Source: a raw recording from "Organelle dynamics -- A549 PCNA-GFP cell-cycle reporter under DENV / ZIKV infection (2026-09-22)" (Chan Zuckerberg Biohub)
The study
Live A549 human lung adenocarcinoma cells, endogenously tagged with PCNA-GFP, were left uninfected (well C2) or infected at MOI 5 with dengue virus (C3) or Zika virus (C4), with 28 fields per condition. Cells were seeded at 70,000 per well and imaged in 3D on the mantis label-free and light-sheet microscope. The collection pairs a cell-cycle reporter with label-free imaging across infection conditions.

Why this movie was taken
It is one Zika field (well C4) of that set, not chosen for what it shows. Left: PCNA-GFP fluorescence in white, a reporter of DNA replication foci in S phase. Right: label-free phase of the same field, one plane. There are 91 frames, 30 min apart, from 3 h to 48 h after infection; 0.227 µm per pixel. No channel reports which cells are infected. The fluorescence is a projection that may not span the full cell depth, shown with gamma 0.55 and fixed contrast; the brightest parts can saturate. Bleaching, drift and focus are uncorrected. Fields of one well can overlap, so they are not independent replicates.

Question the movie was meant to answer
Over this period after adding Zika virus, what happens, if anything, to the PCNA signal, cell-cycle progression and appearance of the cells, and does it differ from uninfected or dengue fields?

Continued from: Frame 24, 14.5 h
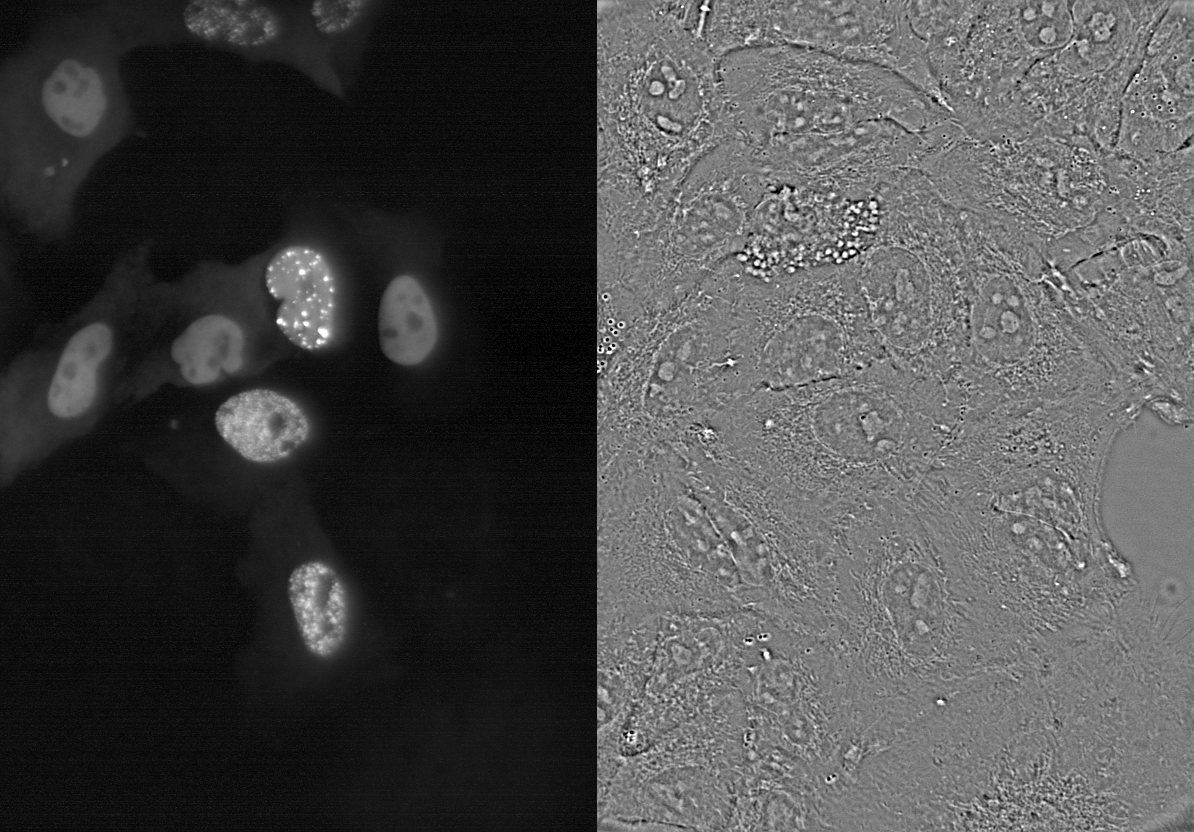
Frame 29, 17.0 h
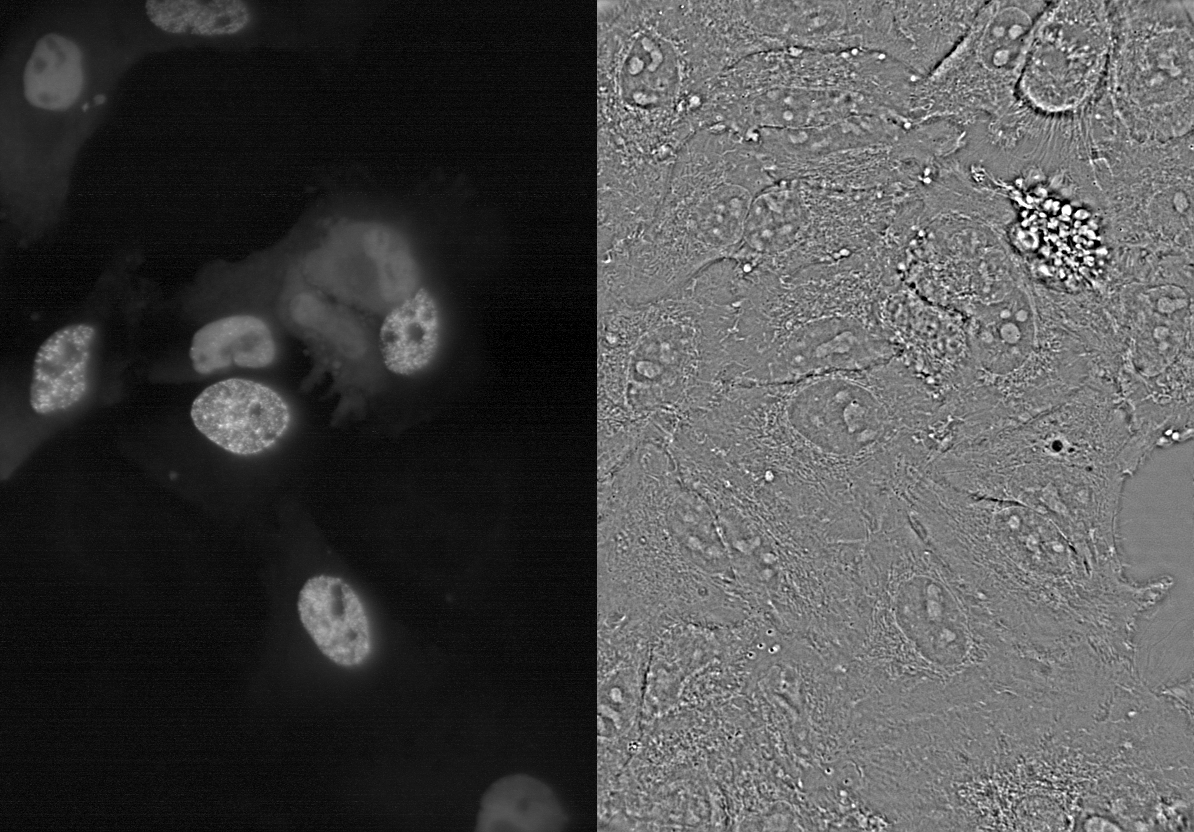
The upper-central cell finishes S phase and divides. Only residual PCNA spots remain at 15.0 h, and the nucleoplasm is smooth at 15.5 h. By 16.0 h PCNA fills a contracted cell, as expected after envelope breakdown; two daughters have separated at 16.5 h and are respreading at 17.0 h. S phase therefore lasted about 11 h and G2 no more than about 1 h.

Two more nuclei enter S. The long-unresolved right-hand nucleus shows the first faint spots at 15.5 h and clear foci by 16.0 h, so it was most likely in G1. The left nucleus, perhaps a daughter of the central cell, becomes focal at 16.5 h.

An unlabelled cell at the upper right blebs at 16.5 h and is a compact cluster of refractile bodies by 17.0 h, probably apoptosis and the first clear death here. Zika could be the cause, but one death could equally be sporadic, and neighbours keep cycling. Near it, another unlabelled cell rounds on retraction fibres, perhaps entering mitosis.

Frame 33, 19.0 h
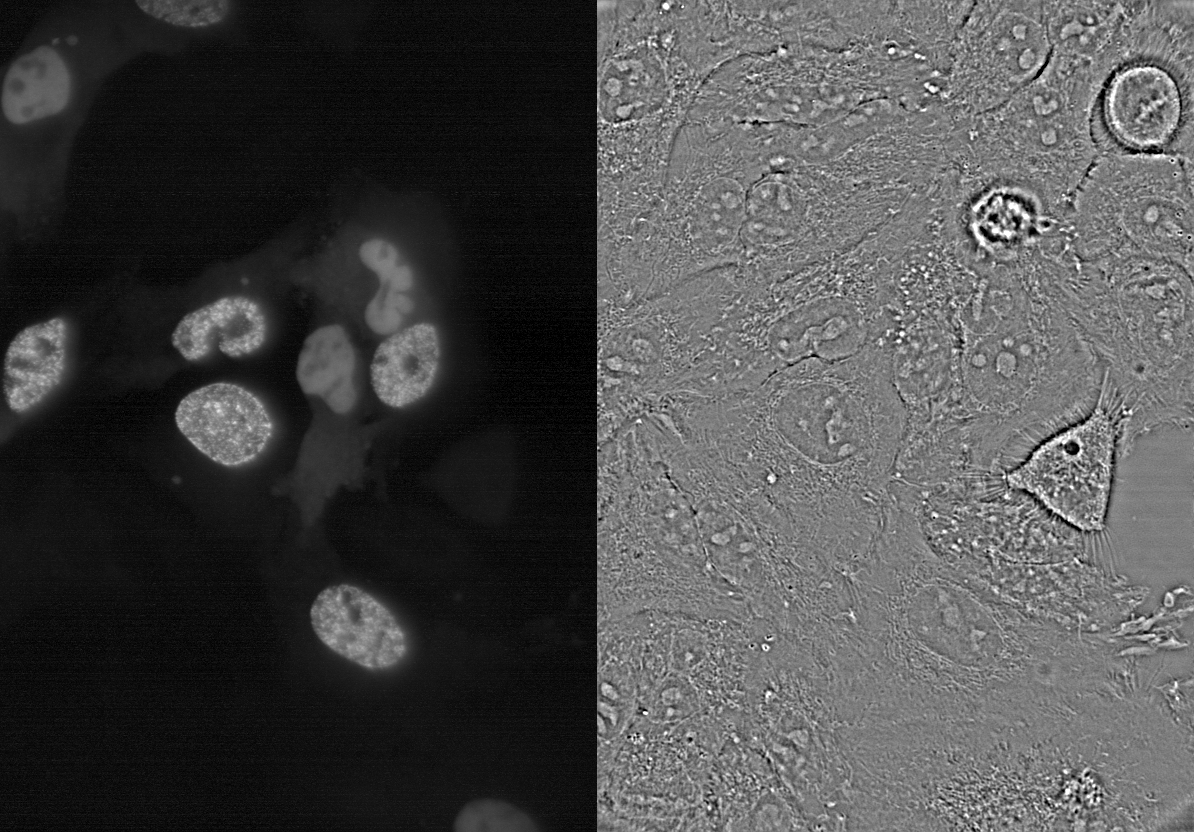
The nucleus just above the large replicating oval one enters S phase: its PCNA is smooth at 17.0 h and gathered into foci around a dark nucleolar region by 17.5 h. It and the left nucleus that became focal at 16.5 h are probably the central cell's daughters, which would give a G1 of roughly 4.5 to 5.5 h. The oval nucleus, replicating since about 11 h, now has fine foci concentrated along its rim, as expected in mid S.

The upper-central cell's daughters return PCNA from cytoplasm to nucleus between 17.0 and 18.0 h and stay smooth, so they are in G1, with lobed nuclei still reshaping.

A barely labelled cell near the sheet's gap rounds at 18.0 h and respreads by 18.5 h, probably after dividing; its vacuole-bearing neighbour contracts at 19.0 h. An upper-right cell is now round with a chromosome-like plate, probably metaphase. The earlier rounded cell beside it had flattened by 17.5 h.

The dead cell condenses into a smaller remnant. Cycling continues, with no Zika-specific effect evident.

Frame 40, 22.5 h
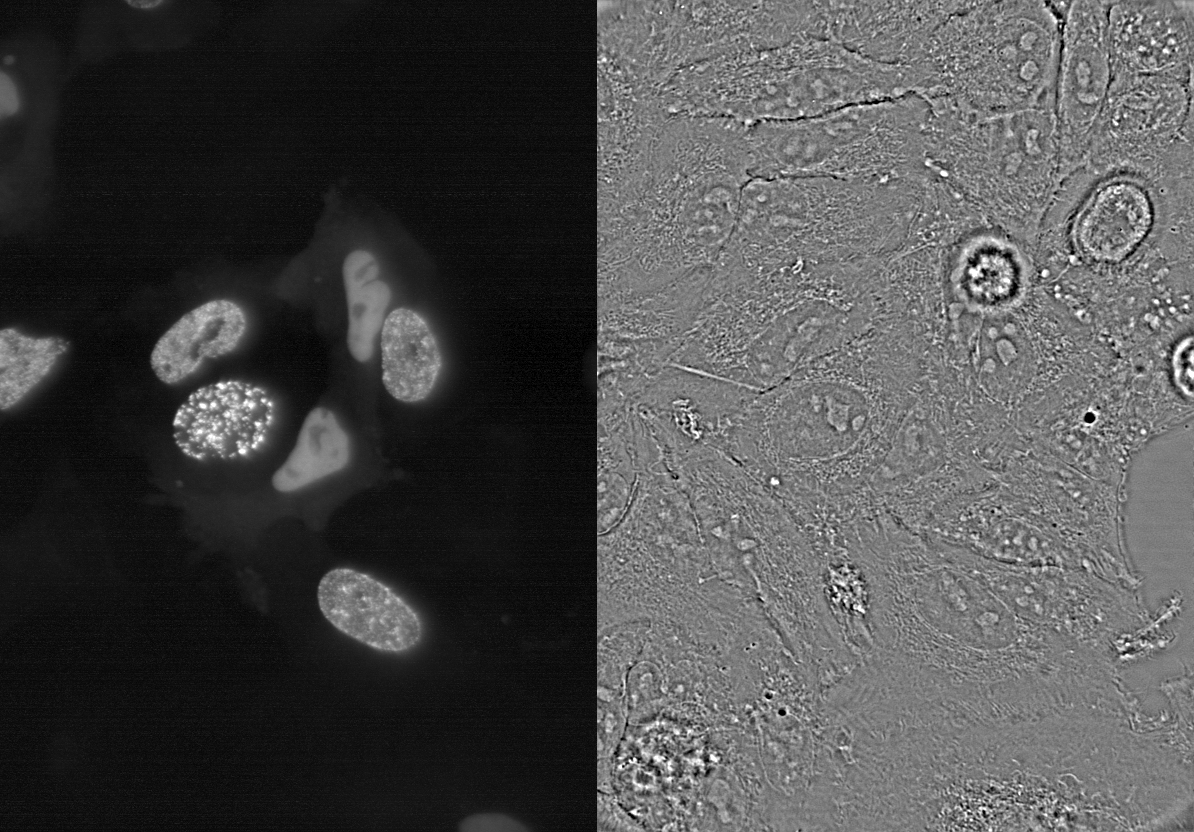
The large oval nucleus advances from mid to late S phase, about 11 h after it began replicating. Its fine, rim-rich PCNA foci become brighter by 21.0 h, then merge into large, separate clusters over darkening nucleoplasm by 22.5 h, probably as clamps concentrate on late-replicating heterochromatin.

The other four replicating nuclei keep finer foci, with a few brighter spots in the lower one. Other cells are not replicating. The upper-central cell's daughters stay smooth about 6 h after division, still in G1, a little longer than the roughly 5 h inferred for other daughters. The upper-left daughter born near 11 h is still smooth after about 11 h, so G1 already varies widely between cells, without being proof of arrest. The large lower-edge nucleus, back in view since 15.5 h, also remains smooth.

The upper-right metaphase cell flattens by 19.5 h, and two adjoining cells there later are probably its daughters. The vacuole-bearing cell respreads by 20.0 h, so its contraction was reversible. Another cell rounds at 22.5 h, perhaps entering mitosis.

A coarse refractile mass appears at the lower left by 21.0 h and then spreads out: a vesiculating or dying cell, or settled remains. Zika could contribute, but nothing identifies it as the cause.

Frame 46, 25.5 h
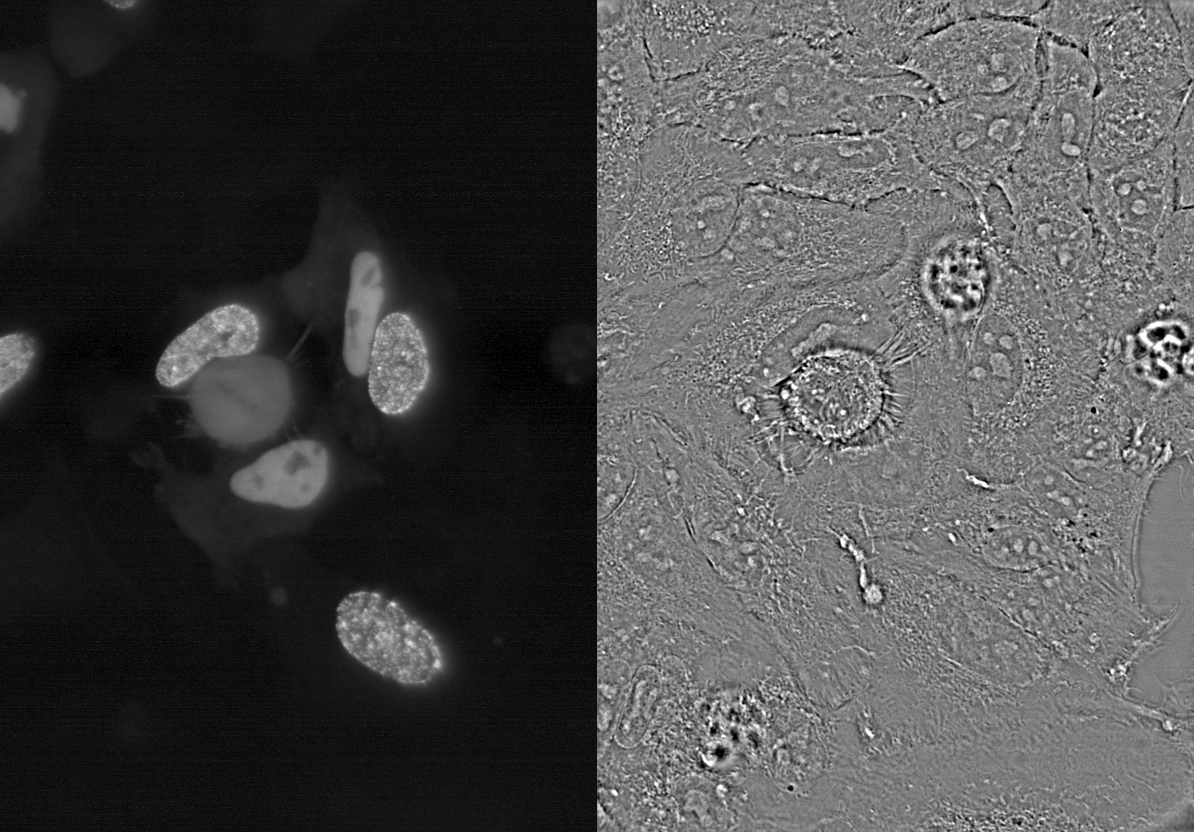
The large oval cell finishes S phase and enters mitosis. Its PCNA is still packed into large, bright clusters at 23.0 h, but by 23.5 h only a few small spots remain over smooth nucleoplasm, as expected when the last late-replicating domains are copied and their clamps unload. S phase lasted about 12 h, close to the upper-central cell's 11 h. After a G2 of roughly 2 h, the cell rounds onto retraction fibres at 25.5 h and dim PCNA fills its body, consistent with envelope breakdown; a faint excluded band may be its chromosomes.

The lower replicating nucleus gains coarser, brighter foci about 11 h into S, and the right-hand one also brightens. The upper-central cell's daughters remain smooth 9 h after division: a long G1, possibly delayed, but their infection status is unknown.

The upper-right cell that rounded at 22.5 h flattens by 23.0 h. Two refractile, globular bodies never respread, so they are probably dead remains, and the lower-left mass compacts. Death and cycling coexist, and neither points specifically to Zika.

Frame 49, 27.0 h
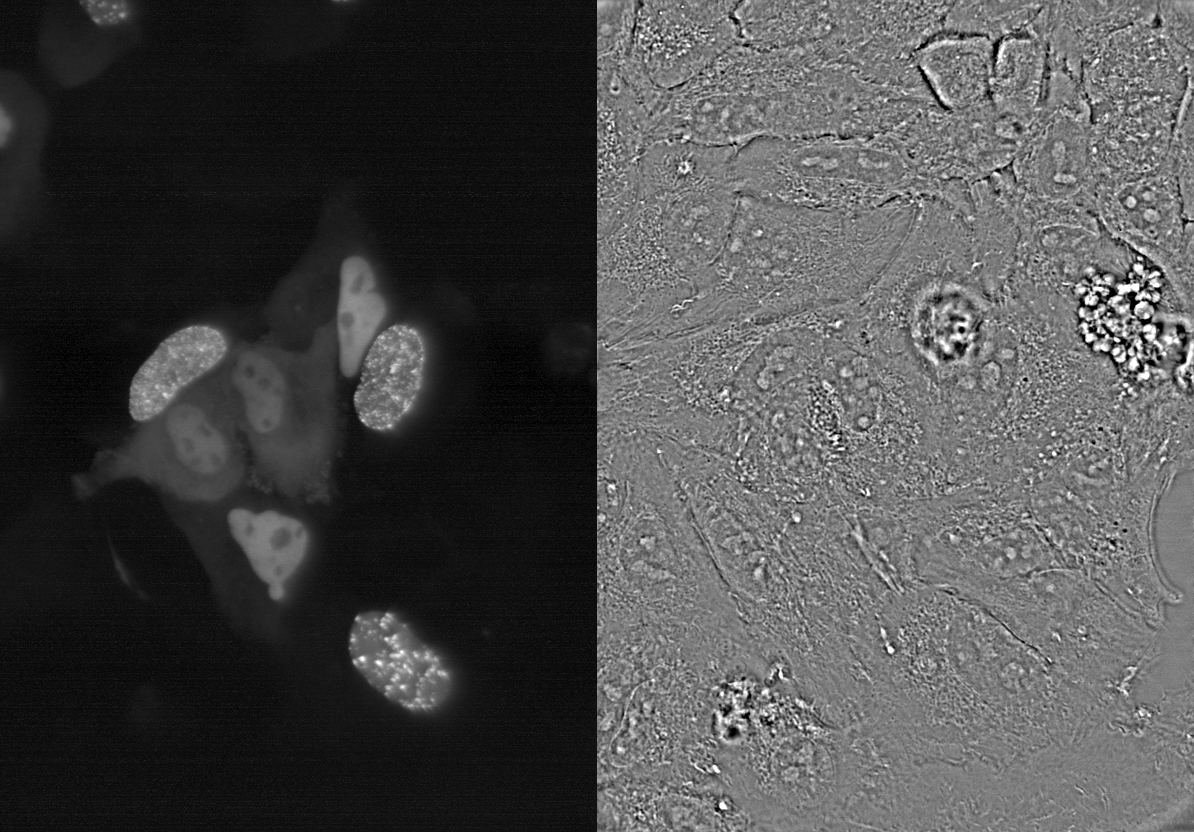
The large oval cell completes division: two daughters are flattening with faint re-forming nuclei by 26.0 h, so the faint PCNA-excluded band at 25.5 h was most likely its metaphase plate. Their nuclei sharpen around dark nucleoli by 27.0 h, but much PCNA is still cytoplasmic, so re-import is unfinished.

The lower nucleus reaches late S about 12.5 to 13 h after entry, its PCNA collecting into separate bright clusters over dim nucleoplasm. The other central replicating nuclei keep finer foci. The upper-central cell's daughters stay smooth 10.5 h after separating, extending their long G1; one has a small nuclear bleb at 27.0 h, perhaps mechanical strain or local weakening of the envelope.

An unlabelled upper-right cell contracts at 26.5 h and is two adjoining cells at 27.0 h, probably a division. Nearby, a cluster of refractile globules appears within 30 min, probably another cell blebbing apart in apoptosis, although drifting remains are possible. Zika's role is unresolved.

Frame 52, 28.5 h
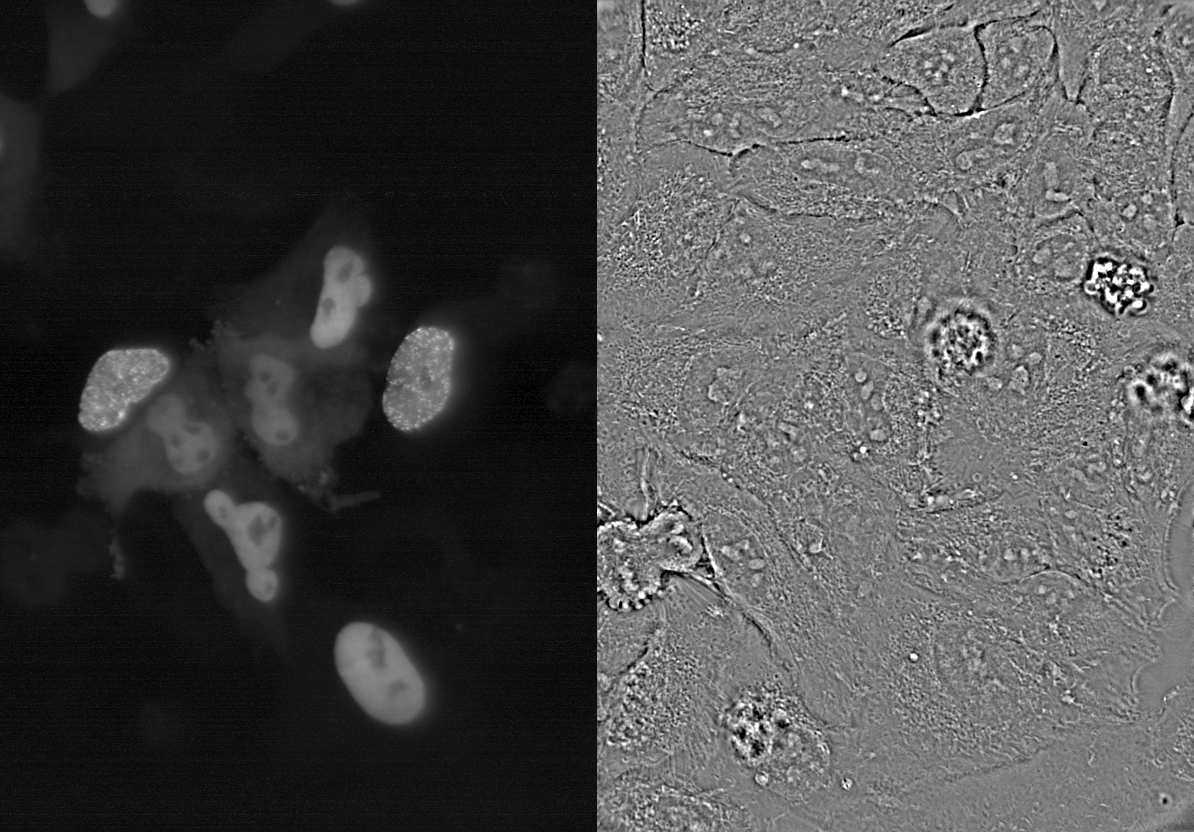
The lower nucleus leaves S phase in under 30 min: its bright PCNA clusters at 27.0 h give way to nearly even nucleoplasm by 27.5 h, as the last clamps unload. S phase lasted about 13 h, and the cell is still in G2 at 28.5 h. The upper-edge nucleus also loses its foci by 28.0 h. The two central replicating nuclei keep theirs.

One of the upper-central cell's daughters grows its nuclear bleb into a rounded lobe and extends a second at the opposite end. PCNA stays concentrated in the nucleus, arguing against a large, persistent rupture. The oval cell's daughters also have indented nuclei. In other work Zika's perinuclear factories and cytoskeletal cages deform nuclei, but incomplete post-mitotic reshaping or contractile strain could explain this too.

A faintly labelled cell at the left rounds on retraction fibres at 28.0 h and is constricted and knobbly by 28.5 h, probably in cytokinesis. The globular cluster compacts, supporting apoptosis.

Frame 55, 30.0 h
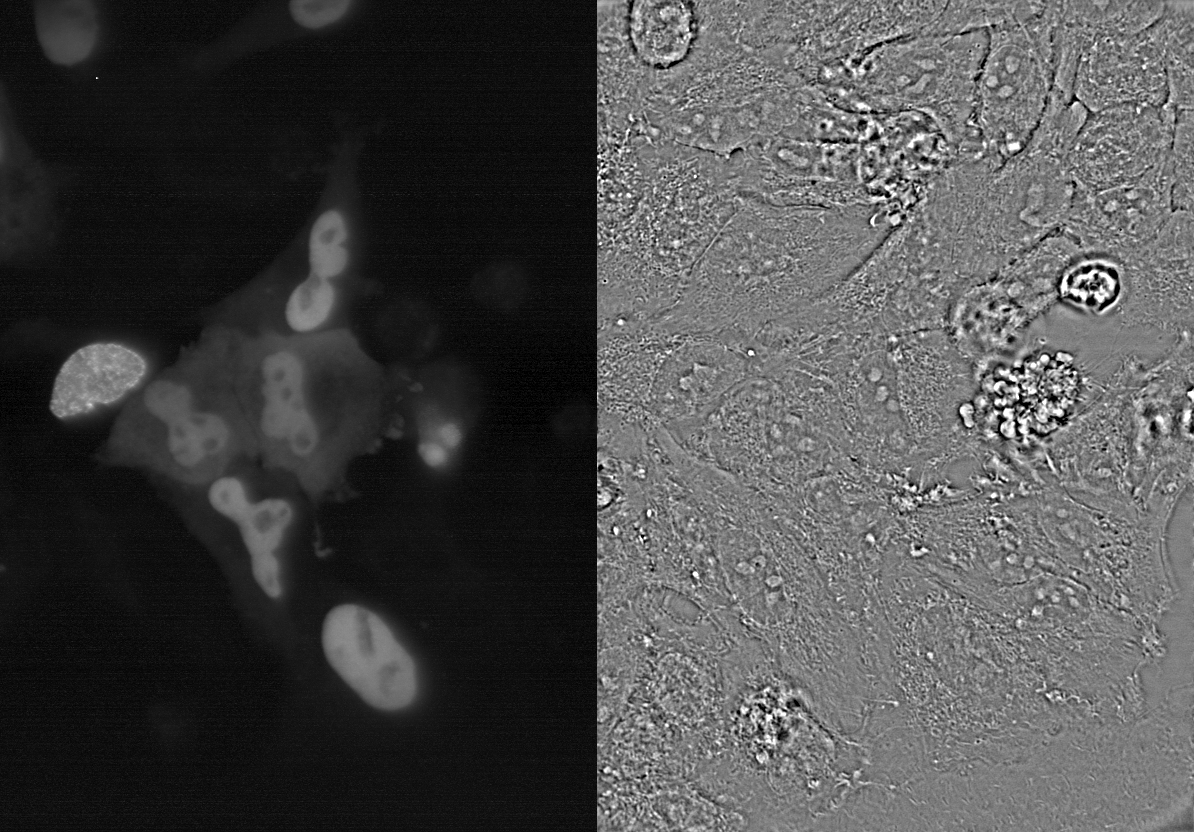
The right-hand replicating cell dies abruptly in S phase. Its nucleus is intact and full of PCNA foci at 29.5 h, about 14 h after S entry; by 30.0 h PCNA lies in two compact bodies with a faint halo, inside a cell broken into refractile blebs. This fits apoptosis with nuclear condensation and fragmentation, and is the first labelled death seen here. An unlabelled upper cell also blebs apart by 29.0 h. Such clustering strengthens suspicion of a Zika effect without proving it.

The upper-edge cell, smooth since finishing S by 28.0 h, rounds with its PCNA dispersed at 29.5 h, so its G2 lasted only about 1.5 h and it still passed into mitosis on the earlier schedule.

The kidney-shaped daughter nucleus of the upper-central cell pinches into two lobes joined by a neck, and its sister stays multilobed; both retain PCNA. The oval cell's daughters hold only 3 to 4 times more PCNA in nucleus than cytoplasm 4 h after separating, whereas the central cell's daughters passed 10 within about 3 h, suggesting slow import or leaky envelopes.

A lower-left unlabelled cell rounds, becomes two and respreads by 30.0 h. The left nucleus, a daughter of the central cell in S since 17.5 h, still replicates; the lower one remains in G2.

